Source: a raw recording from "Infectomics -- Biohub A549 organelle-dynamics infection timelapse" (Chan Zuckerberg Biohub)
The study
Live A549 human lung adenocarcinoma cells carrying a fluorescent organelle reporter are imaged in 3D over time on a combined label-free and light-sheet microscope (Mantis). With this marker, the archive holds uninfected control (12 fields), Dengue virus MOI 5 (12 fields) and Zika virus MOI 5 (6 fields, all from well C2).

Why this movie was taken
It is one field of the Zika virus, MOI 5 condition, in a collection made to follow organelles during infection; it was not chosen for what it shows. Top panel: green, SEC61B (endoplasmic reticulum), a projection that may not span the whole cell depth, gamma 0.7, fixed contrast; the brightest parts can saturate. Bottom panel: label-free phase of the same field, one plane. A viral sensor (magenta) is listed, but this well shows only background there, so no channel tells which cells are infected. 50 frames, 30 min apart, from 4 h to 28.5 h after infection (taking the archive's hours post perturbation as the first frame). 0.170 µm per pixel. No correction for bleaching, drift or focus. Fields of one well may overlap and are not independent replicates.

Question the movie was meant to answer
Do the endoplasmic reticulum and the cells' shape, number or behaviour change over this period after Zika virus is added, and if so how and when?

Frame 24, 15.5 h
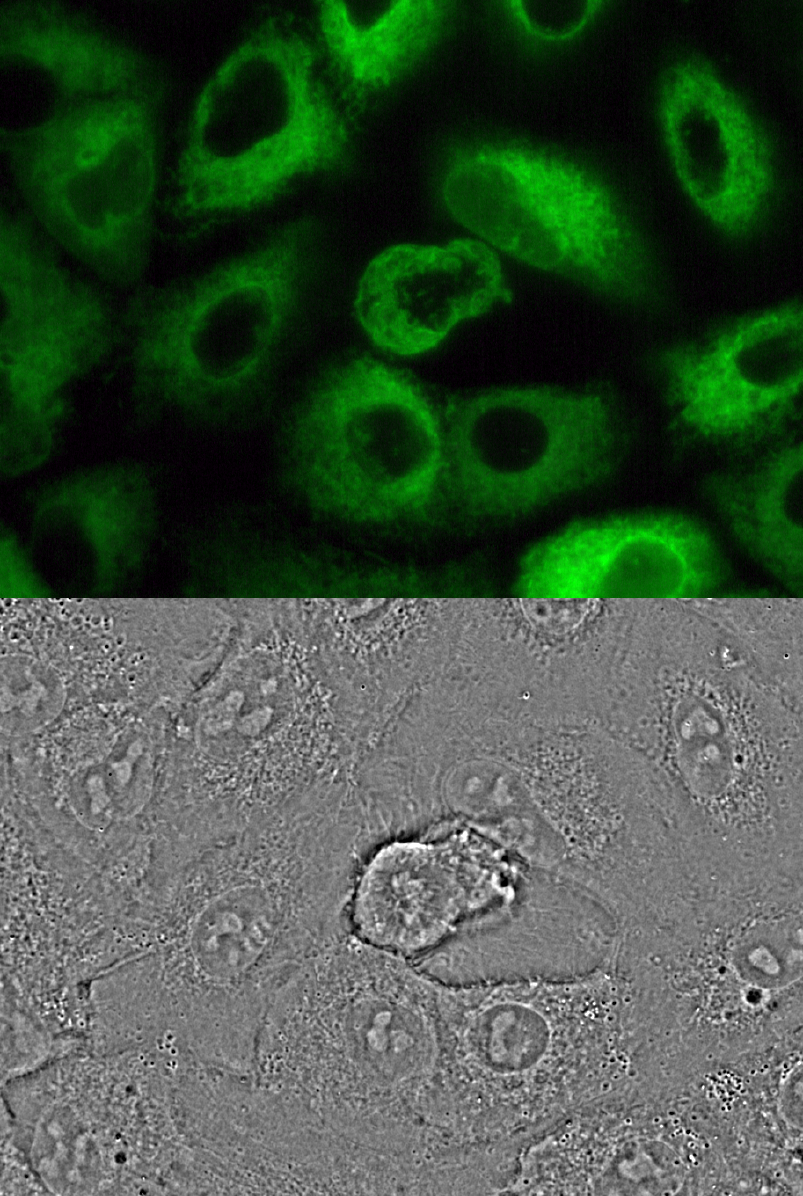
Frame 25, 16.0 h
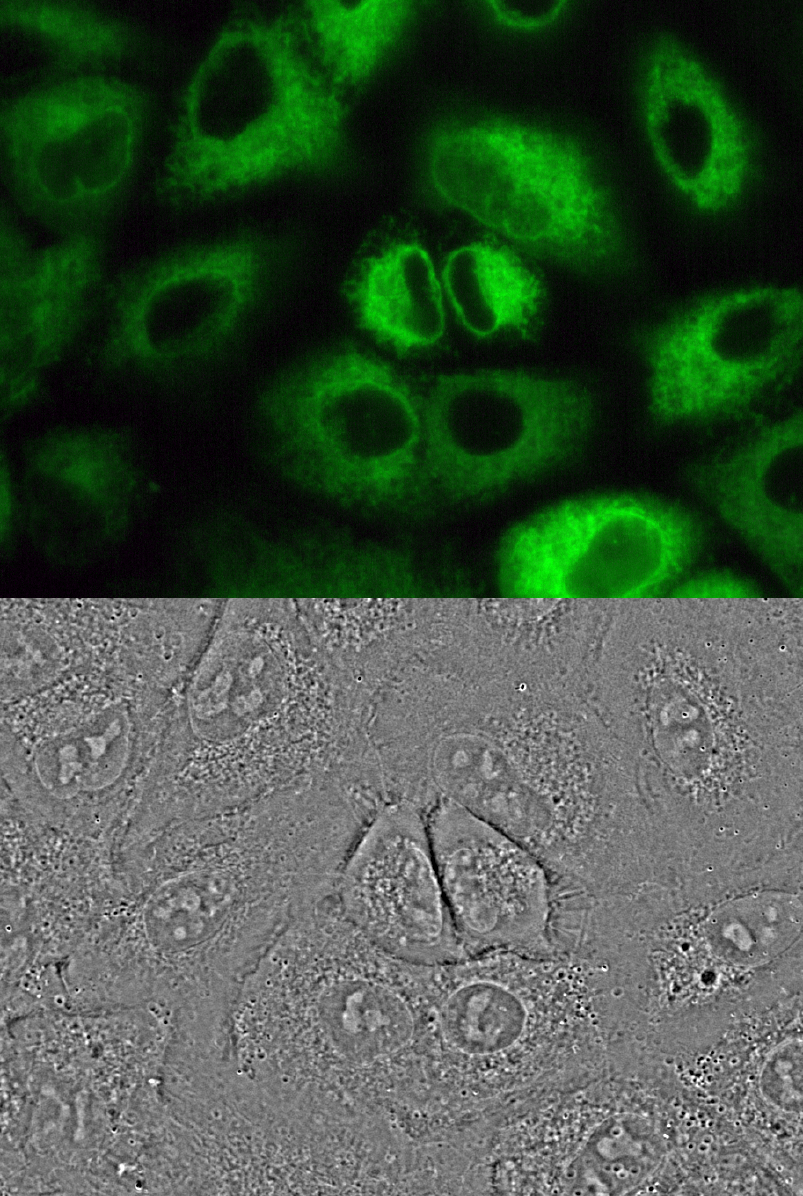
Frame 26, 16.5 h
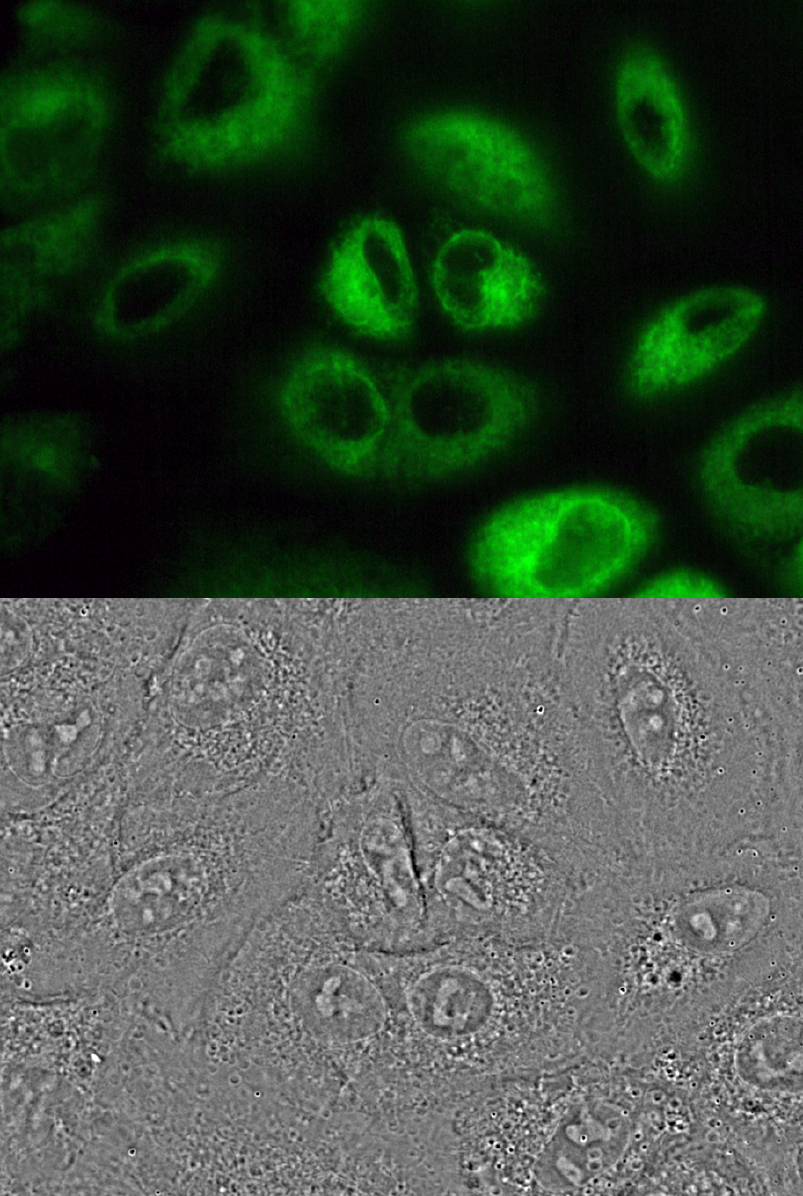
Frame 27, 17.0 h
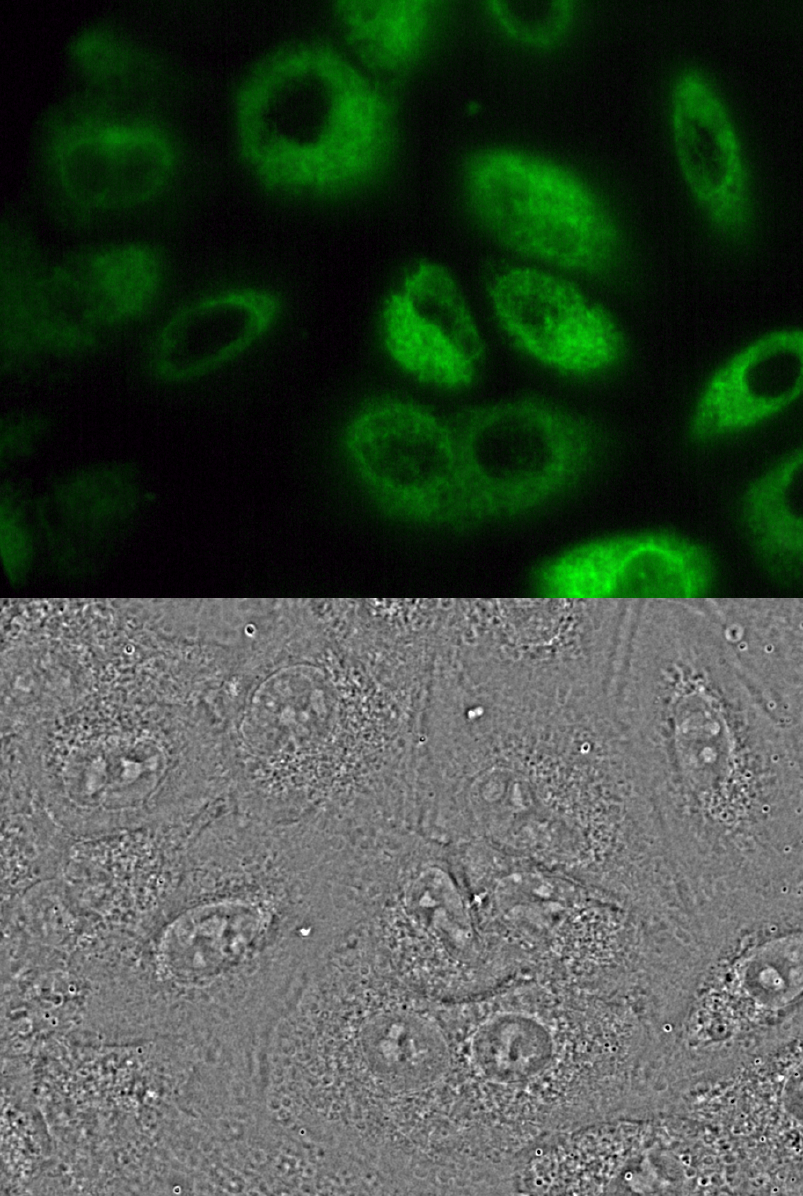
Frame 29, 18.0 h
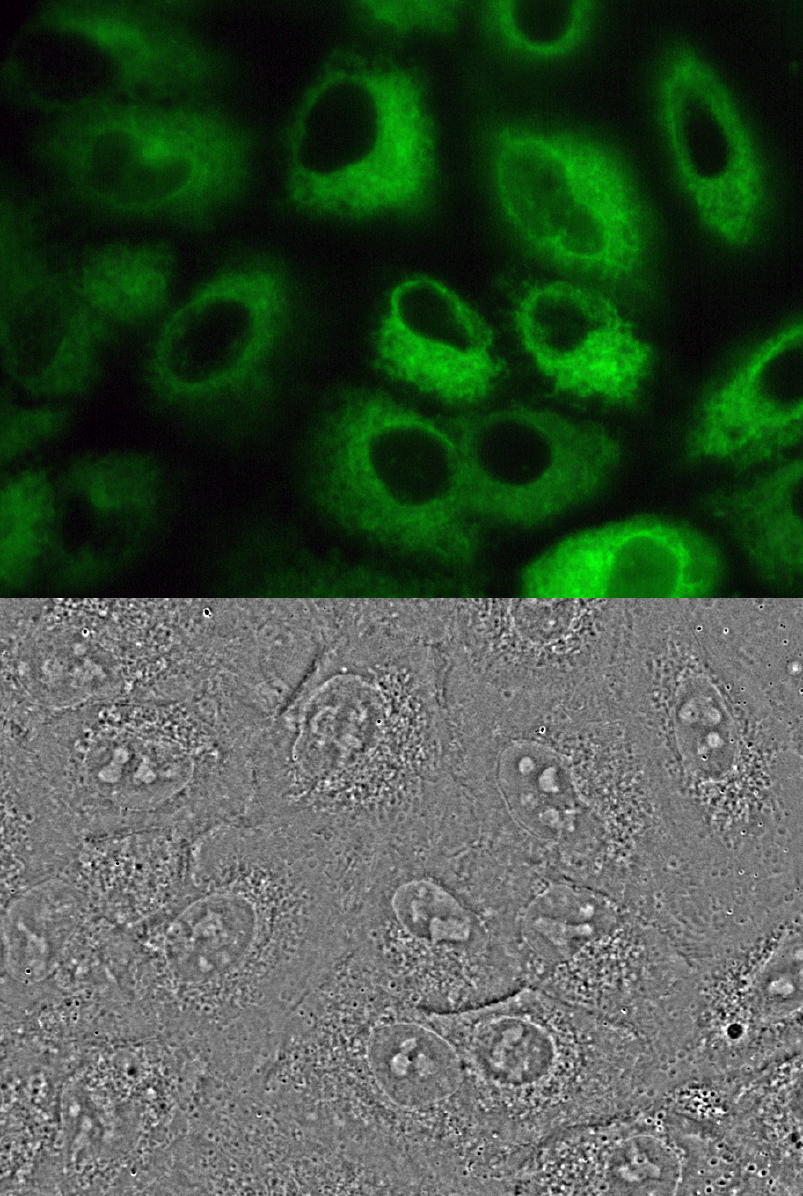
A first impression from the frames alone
Long-lived compact ER bodies in the concavity of nuclei, in only a few cells. Frames: dense SEC61B bodies sit in or over a nuclear notch from about 15 h (upper-left) and 18.5 h (lower-left). They last for hours and stay bright when the rest of the ER drops out of focus at 21.5-22.5 h. Nuclear clefts formed after divisions in this field smooth within hours; these notches do not. Known: Zika gathers ER beside bean-shaped nuclei in other human cells, and flavivirus replication compartments cluster on one side of the nucleus in A549. Inference: these are candidate replication compartments. The alternatives are centrosomal ER packing and reporter-driven ER stacking, and no channel labels virus.

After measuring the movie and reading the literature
Zika-well cells build lasting ER bodies beside nuclei
From about 15 hours after Zika virus was added, some cells in three fields of one well gathered part of their endoplasmic reticulum into a bright lump that lasted for hours, which resembles published Zika virus replication compartments, although nothing here shows which cells hold virus.

Flaviviruses rebuild host endoplasmic reticulum (ER) into compartments where they copy their genome. The first reader proposed such compartments. The deciding tests (virus stain, centrosome marker, EM, replicate wells) cannot be run here, so the cause is untested.

What is seen: in the main movie, 2 of the 3 named cells hold a compact ER body beside a dented nucleus. The upper-left one starts as a small ring at 15-15.5 h and is detected in 14 frames up to 26 h, at about 1.5 times its surroundings. The lower-left one runs from about 18 h to the end, at 2.1 times. The third cell shows only a brief elongated patch. In the focus loss the bodies dim but keep their contrast.

Of 18 bodies scored definite among 134 late candidates, 14 were in three Zika fields, 3 in one dengue field and 1 in two uninfected fields. Eleven last 4 h or more: 10 Zika (9-10 cells), 1 dengue, 0 uninfected. The scoring was only partly blind, the raw detector counts do not separate conditions, and each condition is one well, so this is a suggestive contrast and not a statistical test. Dengue is not clearly rarer than Zika, and is richest if 'possible' bodies are added. No clear perinuclear body was found before 13.5 h in Zika or uninfected fields.

Could processing have made it? The projection covers only part of the cell depth, so it can lay ER over a nucleus and exaggerate a dent, and it can hide bodies. It is unlikely to create a body that persists through cell movement and refocusing. Saturation is excluded; debris explains some hits.

Best guess, about 70%: Zika replication compartments. The nearest opened papers show an ER ring or sphere beside a bean-shaped nucleus in astrocytoma cells, ER clusters converging beside the nucleus from 16 h in live HeLa cells, and one-sided clusters of Zika replication vesicles in A549. Against it: print reports about 80% of infected cells by 24-32 h, while only a minority of cells show bodies here (not counted), and the cores (3.5-22 µm2) are smaller than published main compartments. Centrosomal or post-mitotic packing is the main rival; only 2 of 14 Zika tracks span 10 h by the detector, so persistence weakens that rival without excluding it.

No paper accompanies the data. What is left as new is a live A549 record and one sister pair with bodies soon after division, which is a single unproven case.

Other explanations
1) Centrosomal or post-mitotic ER packing (about 15%). For: in field 000001 both sisters show bodies within about 1 h of leaving mitosis (frames 21-23), and one body elsewhere has a dark centre. Against: 10 Zika tracks last 4 h or more, none in uninfected fields; but only 2 of the 14 Zika tracks span 10 h or more by the detector (a third body, lower-left in the main movie, by eye). 2) Reporter-driven ER stacking, or a well difference in cell state or brightness (about 10%). For: one well per condition; uninfected fields are brighter and could hide bodies. Against: the measure is a ratio, and the bodies appear late. 3) Aggresome or ER-stress cluster without replication (about 4%); print puts aggresome parts and Zika vesicles together in A549, so it overlaps the main reading. 4) Focus, fold or projection artefact (about 1%).

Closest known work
Nearest in shape: PMC8699624 (opened, passages): Zika in SNB19 astrocytoma cells gathers ER into one ring-shaped or spherical body beside a bean-shaped nucleus, centrosome at the core; 23% of infected cells at 12 h, 79% at 24 h; dengue similar but slower. Same: ring or lump, dented nucleus. Differs: other cell line, viral stains, largely fixed cells. Nearest in method: PMC10754076 (opened, passages): live ER reporter in Zika-infected HeLa cells, ER clusters converge beside the nucleus from 16 h, with dsRNA and viral proteins. Same: live ER marker, timing. Differs: HeLa, 50-300 µm2. Nearest in cell type: PMC13288479 (opened, passages): in A549, Zika replication vesicles cluster on one side of the nucleus, about 80% of cells by 24 h. Differs: fixed cells. PMC9640912 (opened, passages): live ER reporter in dengue; perinuclear ER signal rises. PMC7708840: abstract only. PMC13517270: opened by keyword, no match; abstract only. Left as new: only a live SEC61B record in A549 and one sister pair; no new principle.

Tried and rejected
Two detectors rejected: they picked nuclear rims and rounded cells and did not separate conditions. The third found the known bodies with many false hits and its raw counts do not separate conditions either: late tracks were main 12, other Zika 26 and 25, uninfected 18 and 10, dengue 43. The separation therefore rests on my eye scoring of shuffled crops after I had seen sheets of the movies. 'Possible' bodies: dengue 17, Zika 9 (main 0), uninfected 1. The 1 uninfected definite hit had 3 detections over 2 h and was gone by frame 43; 1 of the 3 main-movie hits lies among late bright specks and is probably debris. Early search, frames 1-19, 52 candidates: no clear perinuclear body in Zika or uninfected; bright bands at a rounded cell's edge in uninfected and dengue, a dim edge spot in the main movie, and a diffuse dengue body from frame 17; this set was not formally tallied. A 35-pixel border was skipped. Field overlap was tested by template matching (best 0.85 against about 0.95 for a true match), but narrow overlaps could be missed. Phase shows no distinct matching object. Not run: cell totals, notch duration, division counts, the other listed fields.

